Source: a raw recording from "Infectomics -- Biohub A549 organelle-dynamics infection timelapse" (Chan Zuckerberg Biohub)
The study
Live A549 human lung adenocarcinoma cells carrying a fluorescent organelle reporter are imaged in 3D over time on Mantis, a label-free and light-sheet fluorescence microscope. With this marker the archive has uninfected control (12 fields), dengue virus (12) and Zika virus (6) fields.

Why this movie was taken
It is one field of a collection comparing organelles in infected and uninfected cells; nobody chose it for what it shows. Dengue virus, MOI 5, well C4. Top panel, fluorescence: green = SEC61B (endoplasmic reticulum, ER); magenta = mCherry sensor (viral infection reporter). From general knowledge, not the record, such sensors are anchored in the ER and move into the nucleus once the viral protease cuts them. Bottom panel: label-free phase of the same field, one plane. 50 frames, 30 min apart, from 4 h to 28.5 h after infection (taking the archive's 'hours post perturbation' as the first frame). 0.170 µm per pixel. Fluorescence is a projection that may not span the cells' whole depth, with gamma 0.7 and fixed contrast; the brightest parts can saturate. No correction for bleaching, drift or focus was added.

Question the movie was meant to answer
Do the ER marker, the sensor signal and the cells' appearance in phase change over this period after dengue infection, and if so when and in which cells?

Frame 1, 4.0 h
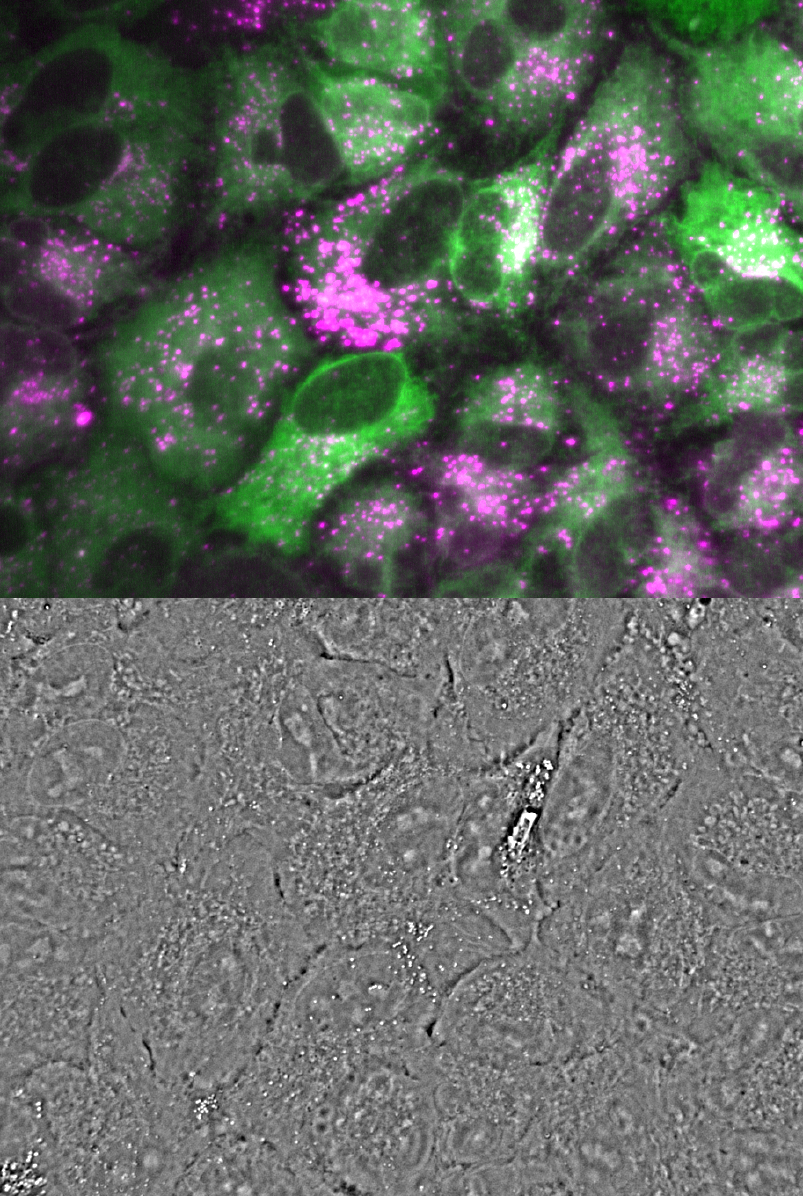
These A549 lung epithelial cells form a nearly confluent sheet. SEC61B, a subunit of the ER translocon, marks the membrane network where secretory and membrane proteins are made. Dengue depends on this same membrane: in other work, the virus enters by endocytosis, its RNA is translated into a polyprotein at the ER, the NS2B-NS3 protease cuts that polyprotein, and the ER is remodelled into replication compartments. If the sensor works as a published ER-anchored reporter does, that protease also frees the fluorescent part to enter the nucleus (PMC9640912), so nuclear mCherry would report viral protein activity inside a given cell.

At 4 h the cells show no clear sign of that activity. Most nuclei hold little mCherry, with only a trace in a few crowded right-edge cells, and the ER spreads through the cytoplasm and wraps the nucleus as a continuous envelope, sharpest in the strongest expressers. SEC61B level varies widely between neighbours, probably reflecting reporter expression rather than infection. The sensor occupies two pools: a faint cytoplasmic haze that also traces nuclear rims, as intact ER-anchored sensor should, and much brighter perinuclear puncta. The puncta are probably lysosomes or autophagic bodies, where acid-resistant mCherry persists, though aggregates are possible. One central cell is packed with large puncta, which alone does not mean it is infected. In phase, the cells are flat and spread, with intact nuclei and distinct nucleoli.

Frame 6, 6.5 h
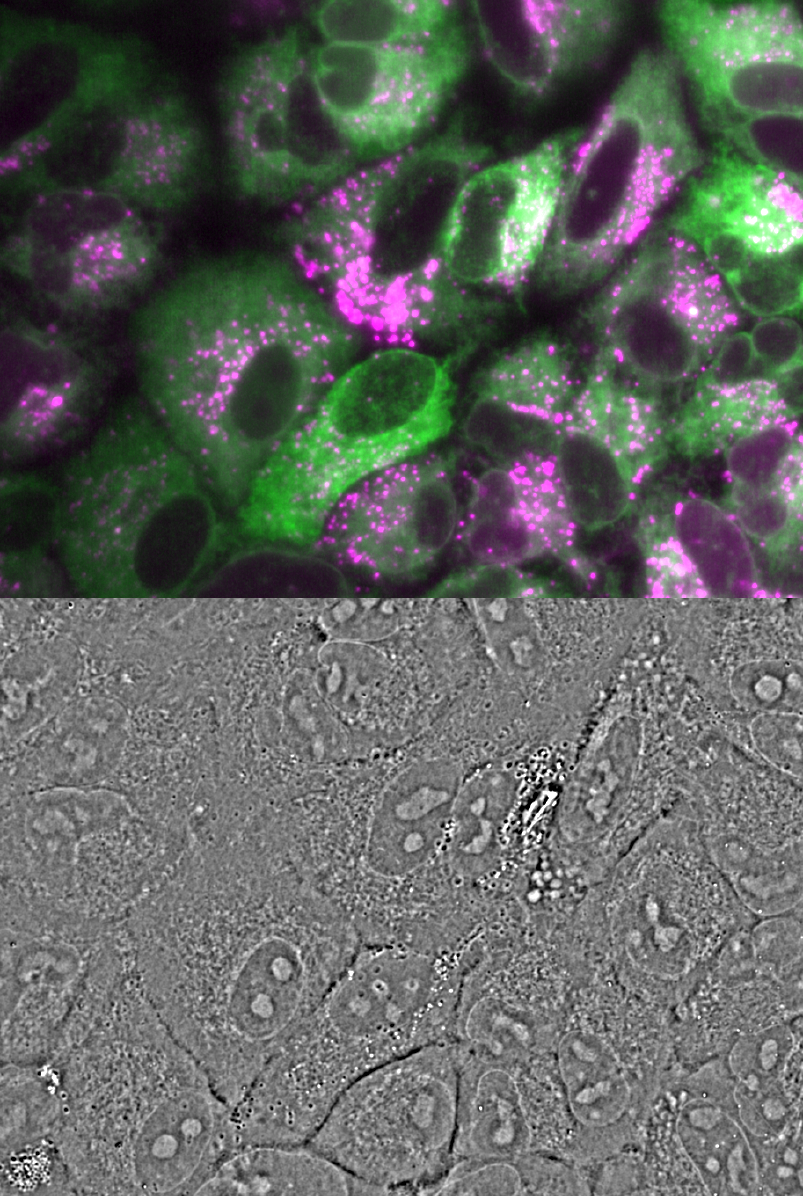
A few cells in the crowded lower-right group now hold weak, diffuse mCherry in their nuclei, while most nuclei across the sheet still hold little. One lower-right nucleus is about four times brighter than the central nuclei, which remain at the level of uninfected wells in the same experiment. This is probably the first sensor cleavage by viral protease in the fastest cells, although a right-edge nucleus already carried a trace at 4 h and no stepwise rise is visible yet. Onset at about 8 h was reported for a similar sensor in other cells (PMC9640912), so this would be early.

The ER is not visibly reorganised: SEC61B still marks a continuous envelope and a broad cytoplasmic network. In the large, dim cell left of the brightest ER cell, scattered puncta have gathered on one side of the nucleus, as lysosomes do when motors carry them inward along microtubules. The brightest ER cell's lower neighbour rounded up near 5 h and then respread without visibly dividing. Sharper nucleoli mostly reflect better focus.

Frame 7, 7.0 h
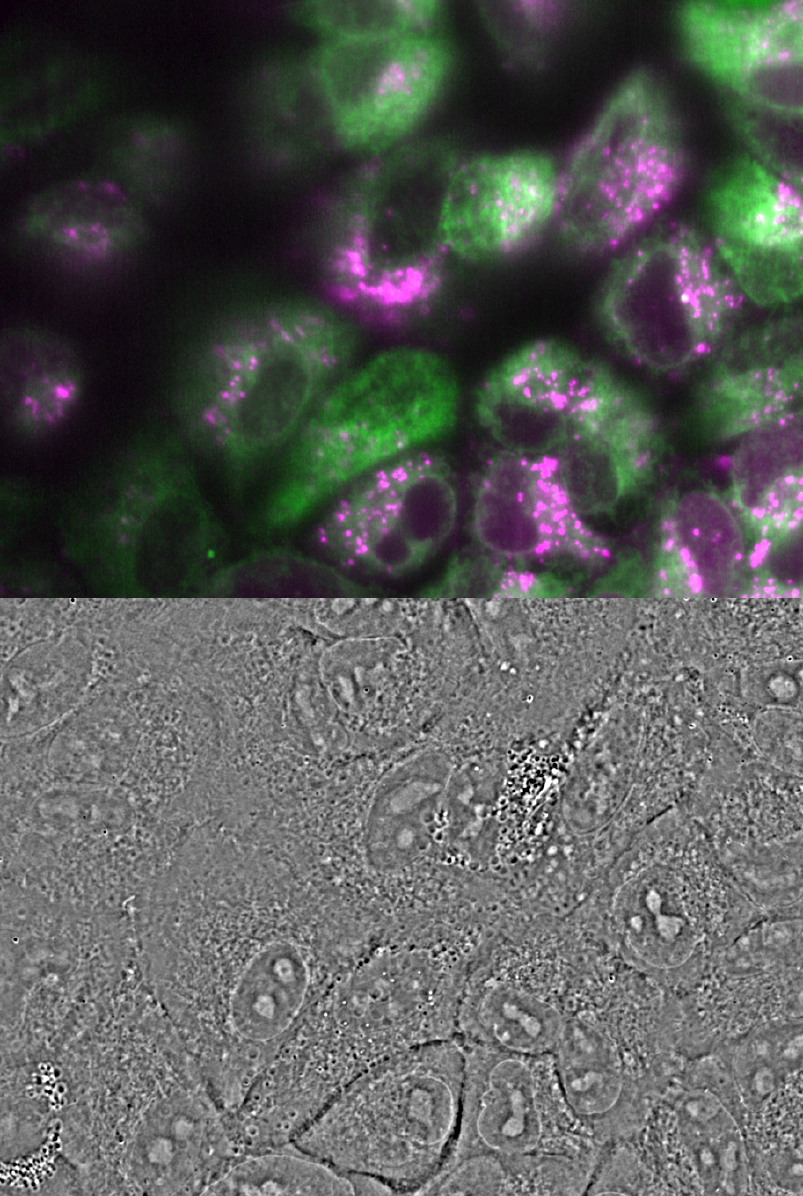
The sheet has probably not changed much in this half hour. The cells seem to shrink and pull apart in fluorescence, but in phase they stay flat, spread and in contact, with nuclei and nucleoli intact. Uninfected wells dim at the same moment, so the fluorescence focus has moved, most likely higher, above the thin lamellae and into the thicker perinuclear cytoplasm. The softer SEC61B network and the blurred envelope of the brightest ER cell are therefore not evidence of ER collapse or viral remodelling, and apparent changes in puncta number cannot be read as lysosome movement.

The weak nuclear mCherry persists in the same lower-right cells, while close neighbours remain darker. That makes a pure focus artefact less likely and suggests a real difference between cells. It has not clearly risen in this blurred view. Baseline leakage of free mCherry is the weaker explanation, because uninfected cells carrying the sensor keep dim nuclei, so early cleavage by the dengue protease is more likely.

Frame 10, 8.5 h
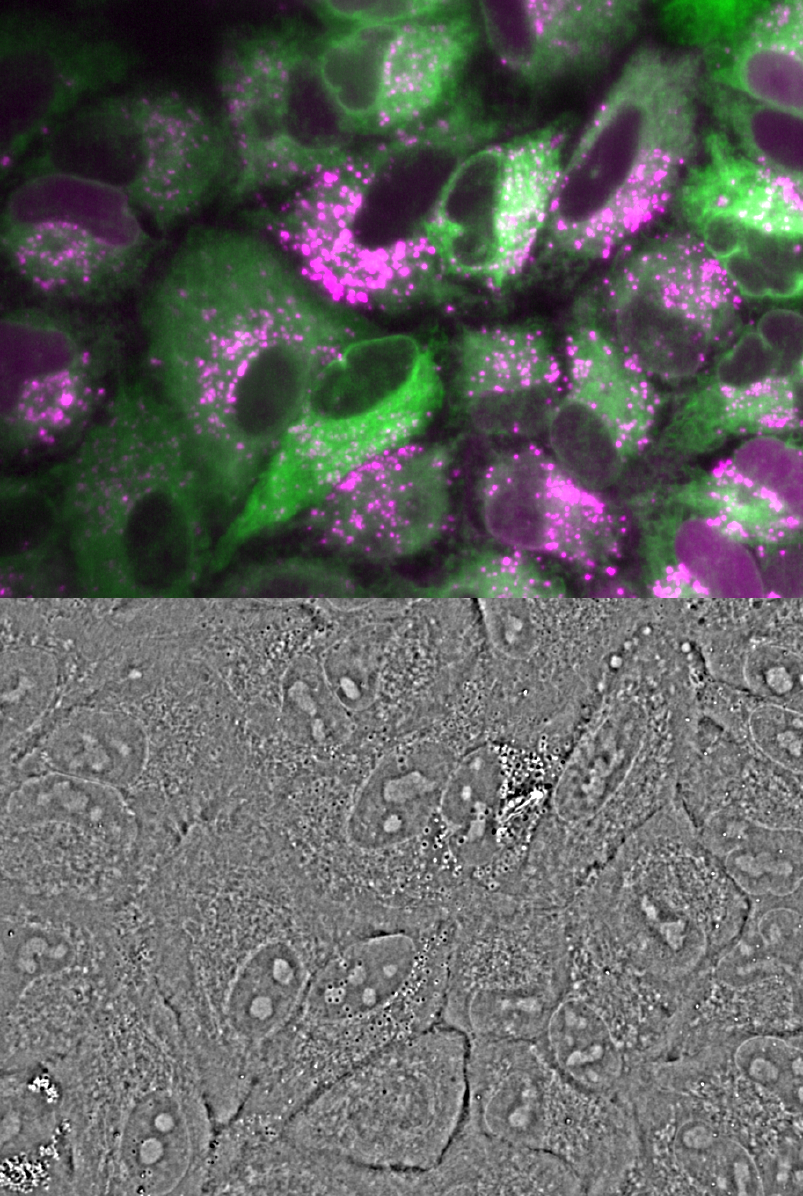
Nuclear mCherry has begun to rise in the fastest cells. One lower-right nucleus has nearly doubled its diffuse signal between 6.5 and 8.5 h in comparably sharp focus, while the central nuclei have barely changed. SEC61B again outlines sharp nuclear envelopes and thin peripheral ER, so the apparent shrinkage at 7 h was a focus effect. The plane has probably dropped: in the lower-centre cell, cytoplasmic ER and puncta now cover the area where its nucleus was visible, while phase shows the cell intact.

Two lower-right nuclei now stand well above the central ones, most clearly from 8 h. Some right-edge and left-edge nuclei also carry mCherry, but they came into focus only during this interval, so its onset there cannot be timed. A rise within one nucleus fits protease cleavage better than fixed differences in baseline, and its timing matches the roughly 8 h onset reported for a similar sensor in dengue-infected cells (PMC9640912).

The central cell loaded with puncta keeps a dark nucleus, so punctate sensor does not predict nuclear sensor; the puncta are more likely a stored or degraded pool. The ER shows no clear viral remodelling.

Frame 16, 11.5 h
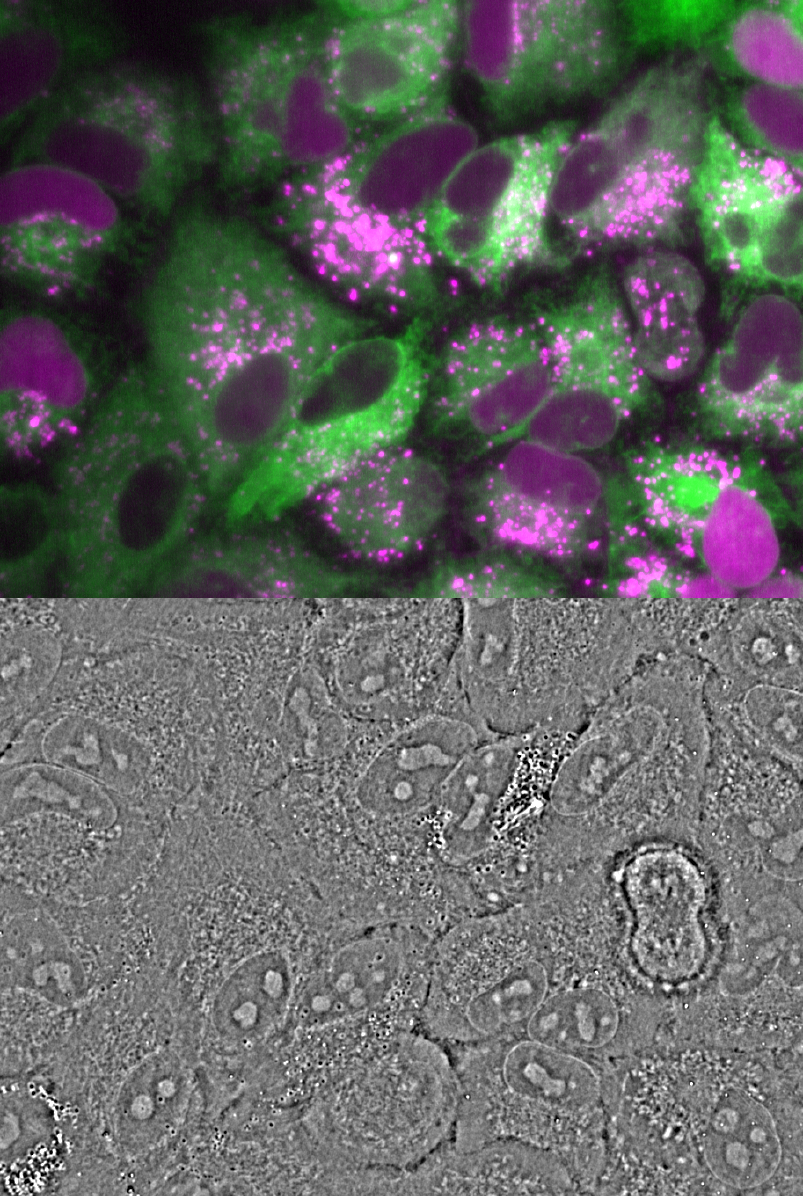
Free mCherry is now accumulating in many nuclei, strong evidence that dengue protease is cutting the sensor. The rise is gradual, clearest from about 10 h, and strongest in the lower-right and left-edge cells. It now includes the puncta-loaded central cell, whose nuclear signal has about doubled since 8.5 h. The bright-ER cell left of centre has only just begun to rise and the lower-left cell stays near baseline, which argues against a uniform background or focus shift. Near-synchronous onset fits MOI 5. Uninfected cells with the same sensor keep dim nuclei over these hours, so spontaneous leakage is an unlikely cause.

In the lower-right cell with one of the brightest nuclei, SEC61B condenses from about 9.5 h into a compact mass beside the nucleus, surrounded by puncta. Flaviviruses gather ER into perinuclear replication sites in other work (PMC10754076), so this may be early viral remodelling, although overexpressed SEC61B could also cluster.

The right-hand cell rounds up by 11 h and is cleaving in two at 11.5 h, its puncta shared between both halves; the sheet still permits division.

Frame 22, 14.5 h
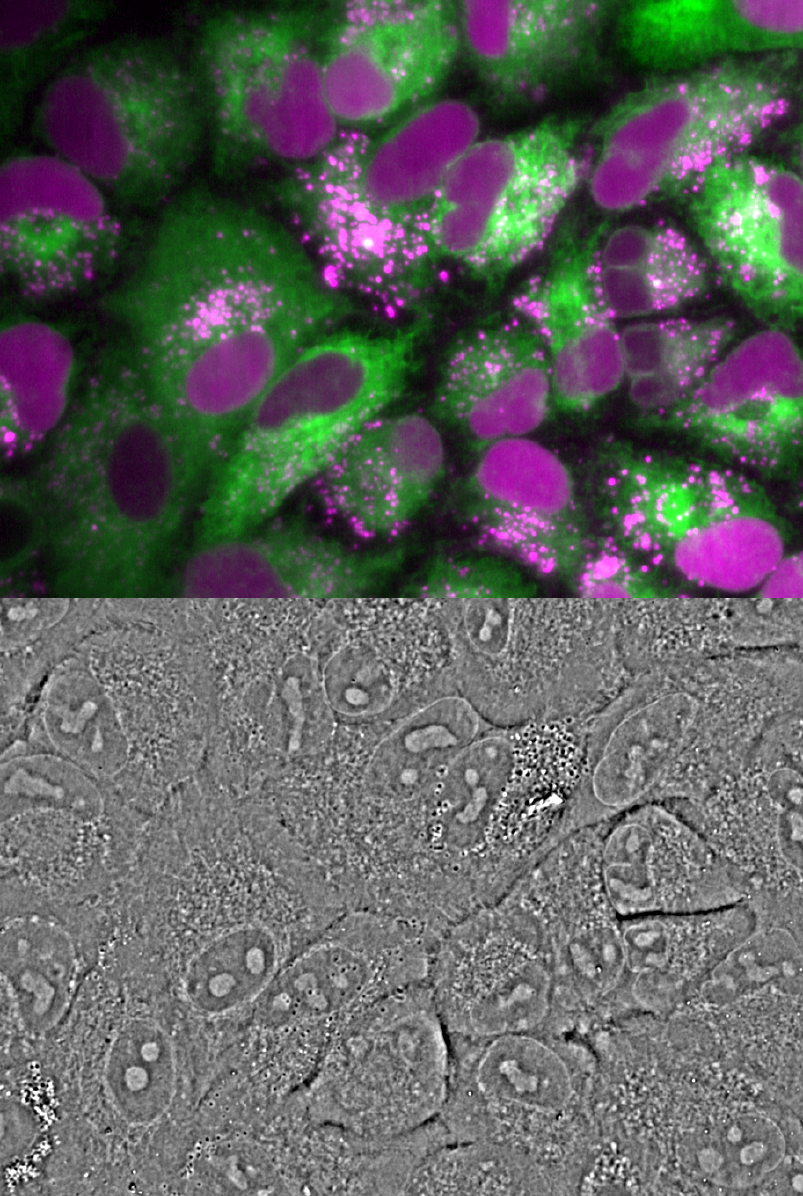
The cells are converting their ER-anchored sensor into nuclear mCherry, as expected if dengue protease keeps cutting it. While nuclear signal builds across the sheet, the diffuse mCherry between puncta in SEC61B-rich cytoplasm has fallen by about a third since 11.5 h; uninfected cells keep this pool constant and their nuclei dim. Loss of precursor with gain of product argues strongly against leakage. The rise now includes the bright-ER cell left of centre, which had barely begun at 11.5 h. The lower-left nucleus stays far dimmer, but that cell held less than half the sensor of its measured neighbours early on, so supply as well as timing or protease level can explain it. Puncta persist, as expected of a stored or degraded pool less open to the protease.

The dividing cell separates by 12 h and its daughters flatten side by side. SEC61B-lined partitions split their nuclei into lobes by 14 to 14.5 h, suggesting deep envelope folds or multiple nuclei after imperfect division. Their nuclear mCherry stays low, perhaps because the mother had little free sensor.

The compact SEC61B mass in the lower-right cell persists but loosens after 13.5 h, so it is not steadily growing; a viral origin remains unproven. Phase shows no cell death.

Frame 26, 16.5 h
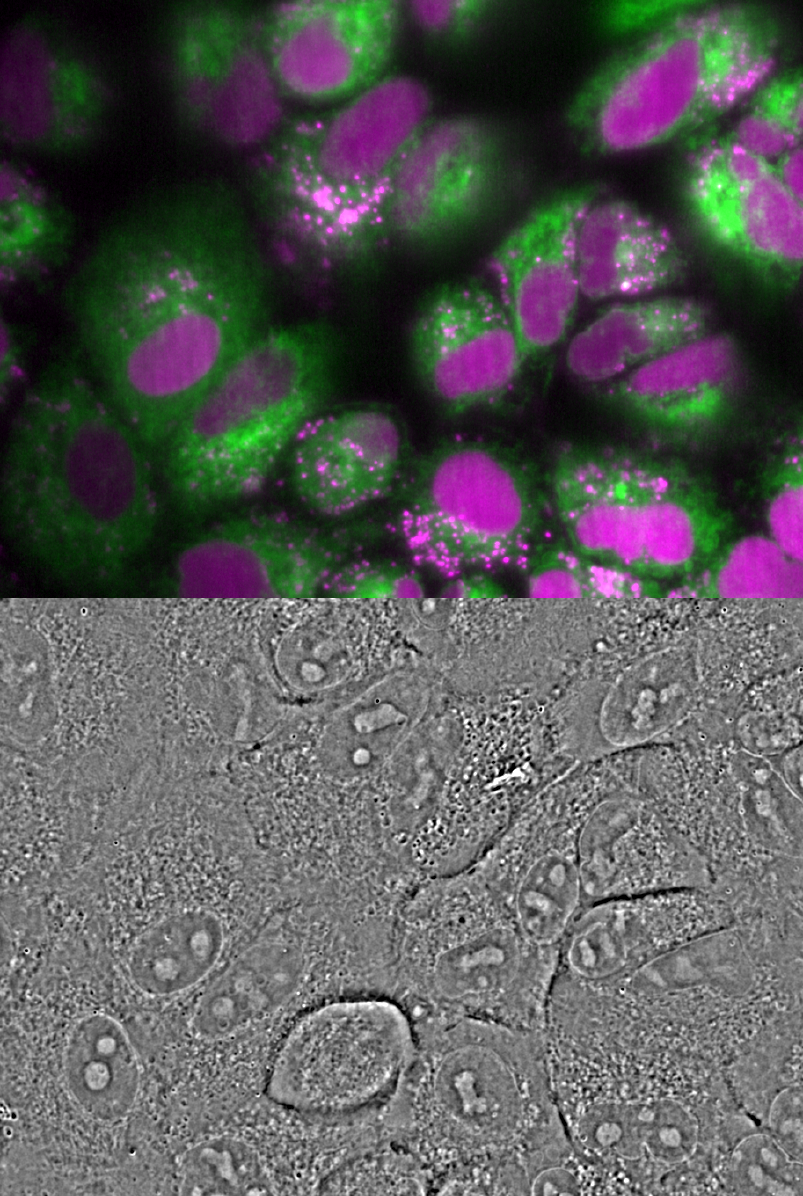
The two daughters of the 11.5 h division are rebuilding more continuous nuclei. The SEC61B-lined partitions disappear first in the upper daughter, whose nucleus is one bean-shaped body by 16 h, while the lower one keeps a short fold at 16 h and is a single lobed nucleus at 16.5 h. This favours deep envelope folds smoothing out over the multiple nuclei I offered at 14.5 h. Their nuclear mCherry seems to rise, but still lags behind most neighbours.

In the lower-right cell with strong nuclear mCherry, the compact SEC61B mass dwindles to a small spot and the nucleus becomes indented from 16 h. That ER mass was therefore not a steadily growing replication site.

The lower-centre cell contracts into a thick-edged oval in phase by 16.5 h. Its mCherry remains confined to a nucleus, so the envelope has probably not broken down for mitosis; early detachment or virus-induced stress is possible.

The apparent gaps at 16.5 h are probably a fluorescence focus shift, since the sheet stays continuous in phase.

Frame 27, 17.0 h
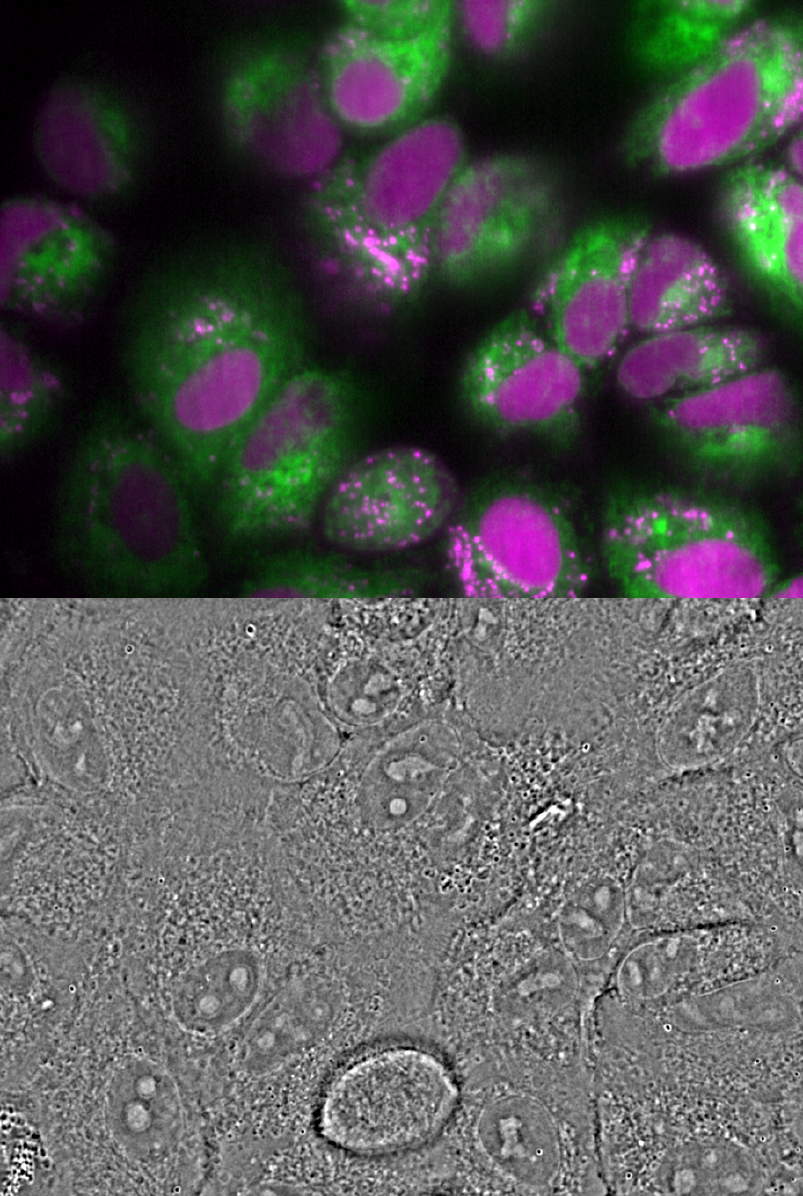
The lower-centre cell has rounded further and no longer confines mCherry to a visible nucleus. At 16.5 h a modest nuclear pool sat at one side of the cell; now that boundary is gone, the puncta are scattered throughout the cell, and phase shows a thick-edged oval without a distinct nucleus or nucleoli. This is probably mitotic entry, in which envelope breakdown would let free mCherry mix into the cytoplasm, so my 16.5 h leaning toward detachment or stress now looks weaker. No condensed chromosomes or spindle are visible, however, and the taller cell may simply hide its nucleus outside the imaged depth.

Elsewhere little changes. The whole field has shifted together, which is not migration. Nuclear mCherry keeps its cell-to-cell ranking, with the lower-left nucleus still dim. The two daughters hold single nuclei, the lower one still notched underneath, and the SEC61B spot in the lower-right cell persists without growing clearly. Neighbouring cells stay spread in phase, so there is no sign of widespread cell death.

